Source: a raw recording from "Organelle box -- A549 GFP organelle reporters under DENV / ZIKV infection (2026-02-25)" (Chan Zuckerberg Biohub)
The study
Live A549 human lung adenocarcinoma cells, each well carrying one GFP-tagged organelle marker, were imaged in 3D every 6 h on a spinning-disk confocal in two uninfected wells, a dengue virus well and a Zika virus well.

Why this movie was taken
It is one of 9 fields from dengue well C2 with the MAP1LC3B marker; the collection also has 9 Zika fields (D2) and 18 uninfected fields (A2, B2) with the same marker. Nobody chose it for what it shows. Left: GFP-tagged MAP1LC3B, a marker for autophagosomes, as a maximum projection that may not span the cells' whole depth (gamma 0.7, fixed contrast, brightest parts can saturate). Right: label-free phase, one plane. No channel reports which cells are infected. There are 4 frames, at 0, 6, 12 and 18 h after the first; filming began a few hours after virus was added, dose not given. Scale 0.352 µm per pixel. No correction for bleaching, drift or focus was added. Cells can move, divide or detach unseen between frames, and fields of one well may overlap.

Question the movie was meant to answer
Do the distribution and brightness of the MAP1LC3B signal, and the shape and number of cells, change over 18 h in a dengue-exposed well, and does any change differ from uninfected or Zika wells?

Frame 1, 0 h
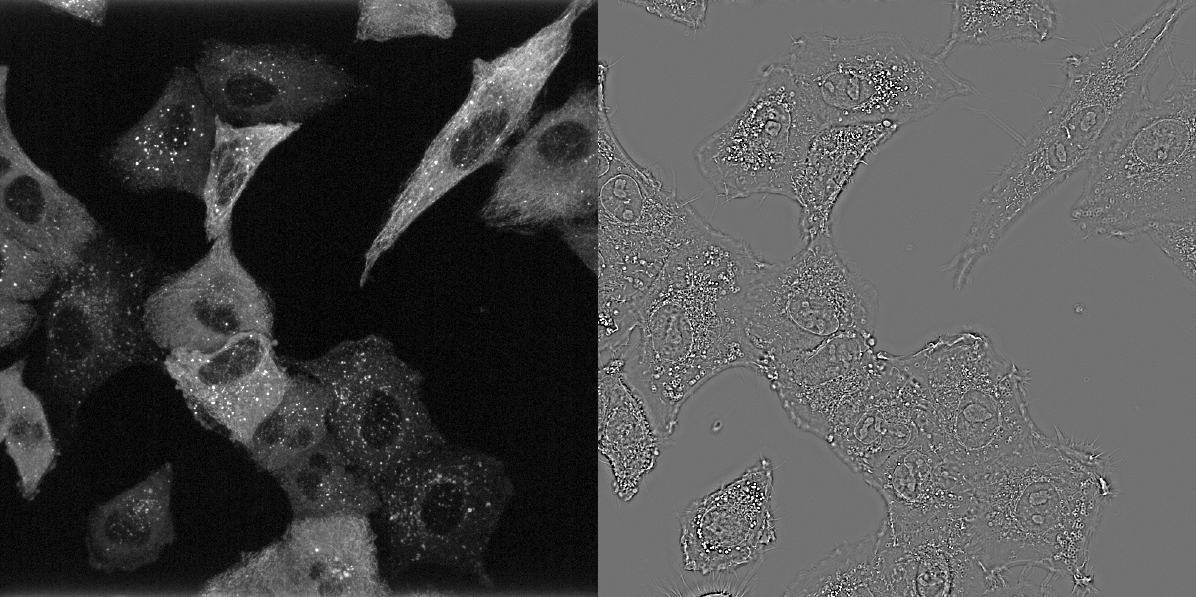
These A549 lung epithelial cells carry GFP-tagged LC3B, which exists in two main pools. Unlipidated LC3B is soluble or associated with microtubules, while LC3B coupled to phosphatidylethanolamine sits on forming and completed autophagosomes, which enclose cytoplasm and fuse with lysosomes. Acid there dims GFP, so puncta mostly report autophagosomes, and more of them could mean either faster formation or slower clearance. In other work, dengue virus replicates on remodelled ER and engages autophagy, including breakdown of lipid droplets [PMC3185800]. This series asks whether exposure shifts the balance between the pools or costs cells.

At this first time point, both pools are present. The brightest cells, including the long spindle-shaped one, show fine fibres along the cell axis and around the nucleus, probably LC3B on microtubules, with puncta scattered among them. Dimmer neighbours have discrete puncta over a weak diffuse background, and nuclei are darker than cytoplasm. Cell-to-cell brightness probably reflects unequal expression of the tag more than unequal autophagy.

In phase, nearly all the cells are spread, attached and subconfluent, with clear nuclei and nucleoli, and the spindle-shaped cell seems to hold two nuclei or lobes end to end. Several cells are packed with refractile granules, perhaps lipid droplets or lysosomes. One cell cut off by the lower field edge is rounded inside a fan of retraction fibres, possibly for mitosis; no widespread blebbing suggests cell death. Puncta also occur during basal autophagy, so nothing here identifies infected cells.

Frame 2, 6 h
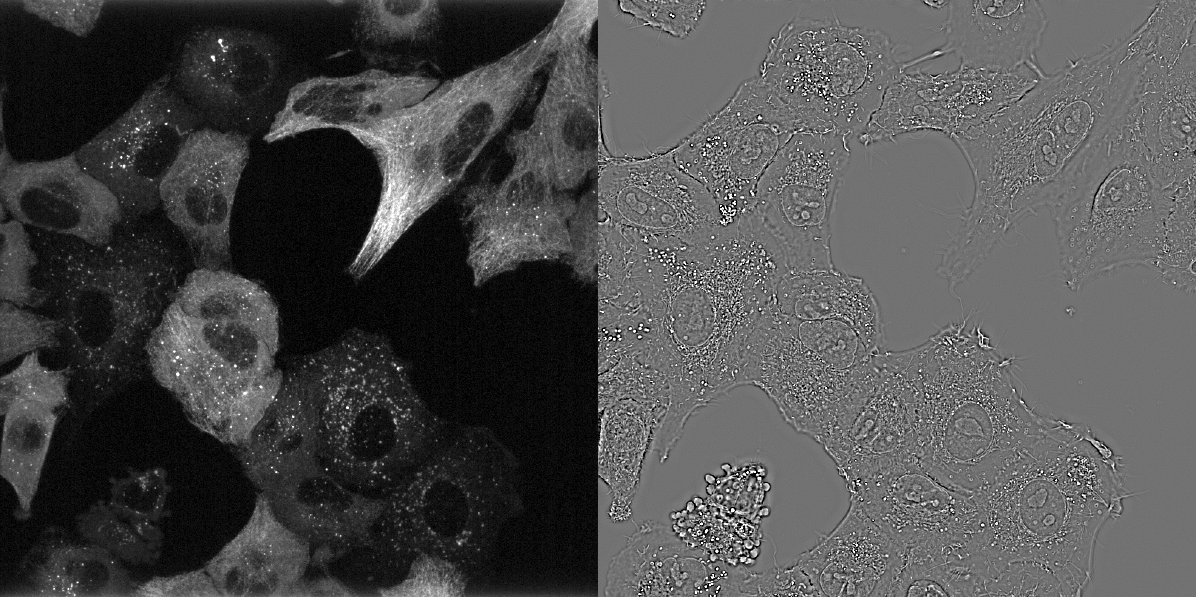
The cells stay motile and mostly healthy, but the granule-packed cell standing alone has changed drastically: its surface is covered in blebs, and a seam now divides it into two bodies. The LC3B-positive area is about the same as before (roughly 900 µm²), and its signal, already weak at 0 h, is only slightly lower, with puncta kept in the upper body. Blebs form when actomyosin pressure detaches membrane from the cortex, which happens in apoptosis but also in cytokinesis and spreading [PMC6391022]. A blebbing division or early death would both fit, and a second cell moving in is possible; dengue need not be the cause. Other granule-rich cells remain spread.

The spindle-shaped cell has spread into a broad, fan-like body beside a bright neighbour. Its LC3B fibres now run in parallel and converge in the narrow tip, as expected if microtubules realign with the new shape. Its puncta have not clearly become fewer, though they stand out less among the fibres. Phase shows two overlapping nuclear outlines, so it probably already has two nuclei or a lobed one.

Dim cells in the lower cluster keep many puncta, and one cell near the top has a bright clump beside its nucleus, possibly clustered autophagosomes. The cells show no shared shift between LC3B pools.

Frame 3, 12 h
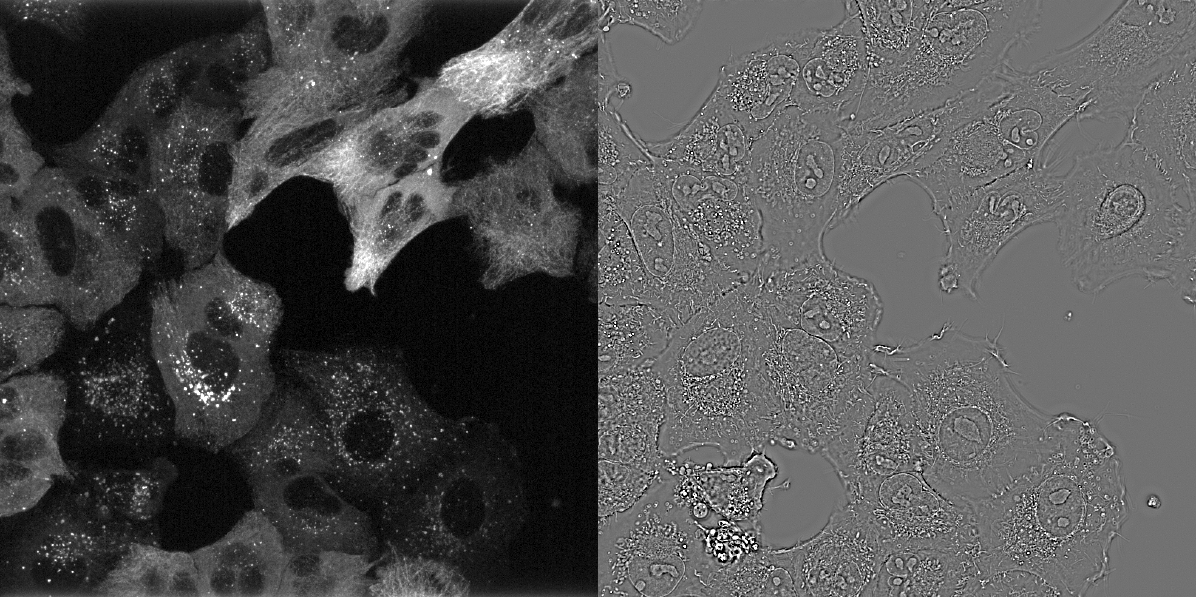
Several cells have changed how they handle LC3B. In two central neighbours, puncta that were scattered at 6 h are replaced by large, bright ones crowded beside each nucleus, most densely in the lower cell. The share of the pair's LC3B signal held in puncta has about doubled (3% to 7%) while the diffuse signal has fallen. The dim cell to their left has done the same: its puncta have roughly doubled and pack against one side of the nucleus among its granules. More LC3B has probably moved onto autophagosomes, which dynein can carry toward the cell centre where lysosomes gather [PMC4906411]. Faster formation, slower clearance or clustering would each fit, and dengue is only one possible trigger. The large dim lower cell keeps dispersed puncta, so not every cell responds.

Where the bright fan-like cell stood, two bright cells now meet along a thin seam. They may be its daughters, although a neighbour could have moved in. Both have several LC3B-dark nuclear lobes, but the fan-like cell already showed two nuclear outlines, so lobing need not be new. LC3B is now smooth around their nuclei, with a fibre mesh toward the tips.

At the site of the blebbing cell, a ruffled, attached cell with puncta beside its nucleus lies next to a compact refractile mass about 17 µm across. One of the two bodies may have recovered and the other died. Other cells remain spread and have partly closed the gaps, so death has not become widespread.

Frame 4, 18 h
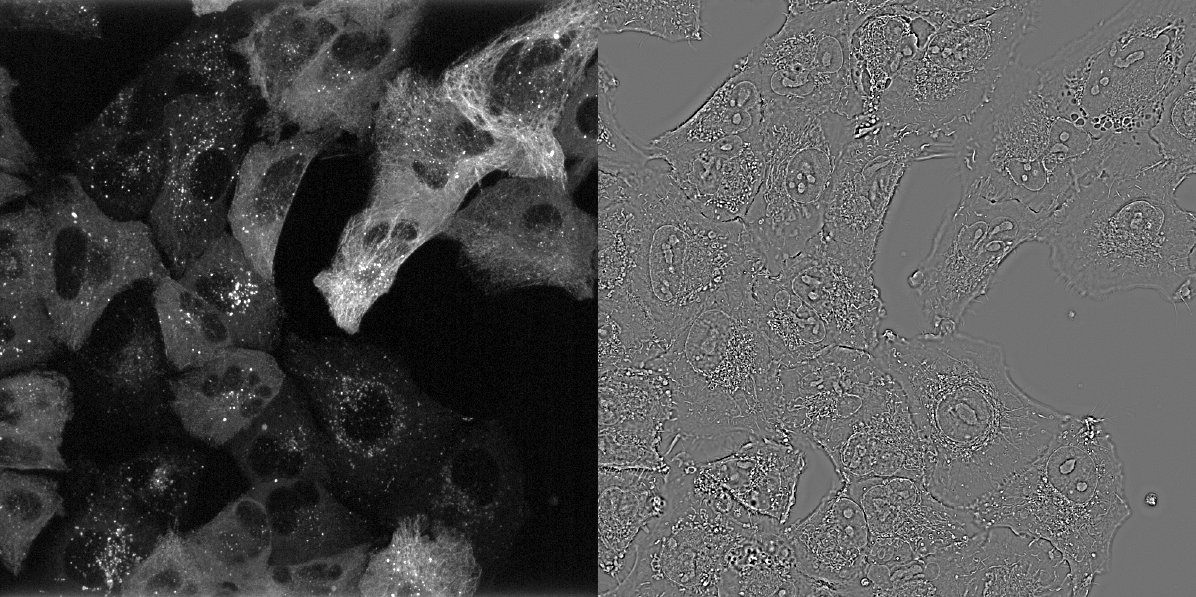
Autophagosome load keeps changing cell by cell, and some 12 h accumulations have reversed. The lower central cell's dense perinuclear cluster is gone: two smaller cells with few puncta and diffuse LC3B much like that cell's occupy its place, possibly its daughters, though migration could also explain this. Above them, a dimmer cell keeps tightly clustered puncta. The dim cell to the left has lost most of its bright puncta, which leaves a faint haze beside the nucleus, as clearance would. In the large dim lower cell, puncta have dimmed and thinned out in the periphery while those near the nucleus stay about as numerous, so selective loss explains its perinuclear look at least as well as inward transport.

The lower bright cell has more and brighter puncta between its nuclei and its tip, about 50% more, while its LC3B fibres persist, so lipidated LC3B has probably risen there. Its nuclear lobes have lasted 6 h, favouring a stable binucleate or lobed state over breakdown during death. The elongated cell beside it has pulled away, leaving probable retraction fibres across the new gap.

The bright cell at the upper right has acquired a ring of round bodies, about 2 µm across and dark in phase, which exclude LC3B, with fibres weaving around them; the part in view at 12 h had none. They could be vacuoles, swollen endosomes or lipid droplets.

The ruffled cell at the blebbing site has spread, and most cells remain so; death is not widespread. Infected cells are unmarked, so none of this can be assigned to dengue within this field.

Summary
LC3B shifts between a pool that is soluble or on microtubules and a lipidated pool on autophagosomes, so puncta reflect the balance of formation and lysosomal clearance. At 0 h these A549 cells showed both pools: bright cells had microtubule-like fibres, and dim neighbours had mostly scattered puncta. By 6 h one granule-packed cell had become a blebbing, two-part body that kept its weak LC3B; at 12 h an attached, ruffled cell and a compact refractile mass stood there, so a blebbing division with loss of one product is as plausible as simple apoptosis. Also at 12 h, two central cells and a dim cell to their left held many perinuclear puncta, consistent with autophagosomes accumulating or clustering near lysosomes. By 18 h the left cell had lost most of its bright puncta, two smaller cells with few puncta occupied the lower central cell's place, and a lower bright cell gained puncta and kept its fibres. Most cells stayed spread and motile while gaps narrowed.

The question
This movie and five comparison fields answer it partly. LC3B distribution changed in individual cells, sometimes reversibly, while mean brightness per cell area stayed nearly level. Cell cover rose from about 57% to 83%, through spreading, division, immigration or a mix; two uninfected fields filled similarly (72% to 92%, 38% to 62%). Bright puncta per cell area ended slightly higher here, about doubled in a second dengue field, rose in two Zika fields and fell in both uninfected fields. That hints at higher autophagosome load with virus, but starting values overlapped, each condition is only one or two wells, and this field shows little net rise. Perinuclear clusters, blebbing granular cells and lobed nuclei also occur without virus. Both Zika fields developed large vacuoles in many cells by 18 h, known for Zika in other cells [PMC7508361]; the dengue fields did not. Causation by dengue remains unproven because infected cells are unmarked.

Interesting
1. The left dim cell's puncta roughly doubled by 12 h, then fell back by 18 h. This could be a burst of autophagosome formation followed by clearance, or a temporary block. I am fairly sure of the rise and fall, unsure of its cause. Minute-scale imaging with a tandem pH-sensitive LC3 reporter, bafilomycin and viral-antigen staining would test it.

2. In the upper-right bright cell at 18 h, LC3B fibres surround round, LC3B-free bodies that were not visible at 12 h. One cell in the second dengue field did the same by 18 h; the two uninfected fields showed no such ring, only a small clump of dark bodies in one cell. They could be swollen ER or endosomes, or lipid droplets. I am confident of the match, not of identity or cause. BODIPY, ER, LAMP1 and viral-antigen labelling would distinguish them.

3. Several bright cells have lobed or multiple nuclei, and the spindle-shaped cell already seemed to have two at 0 h. Uninfected fields contain many such cells, so this is probably a baseline trait of this line, perhaps from earlier faulty mitosis. DNA and lamin labelling followed through division would test this.

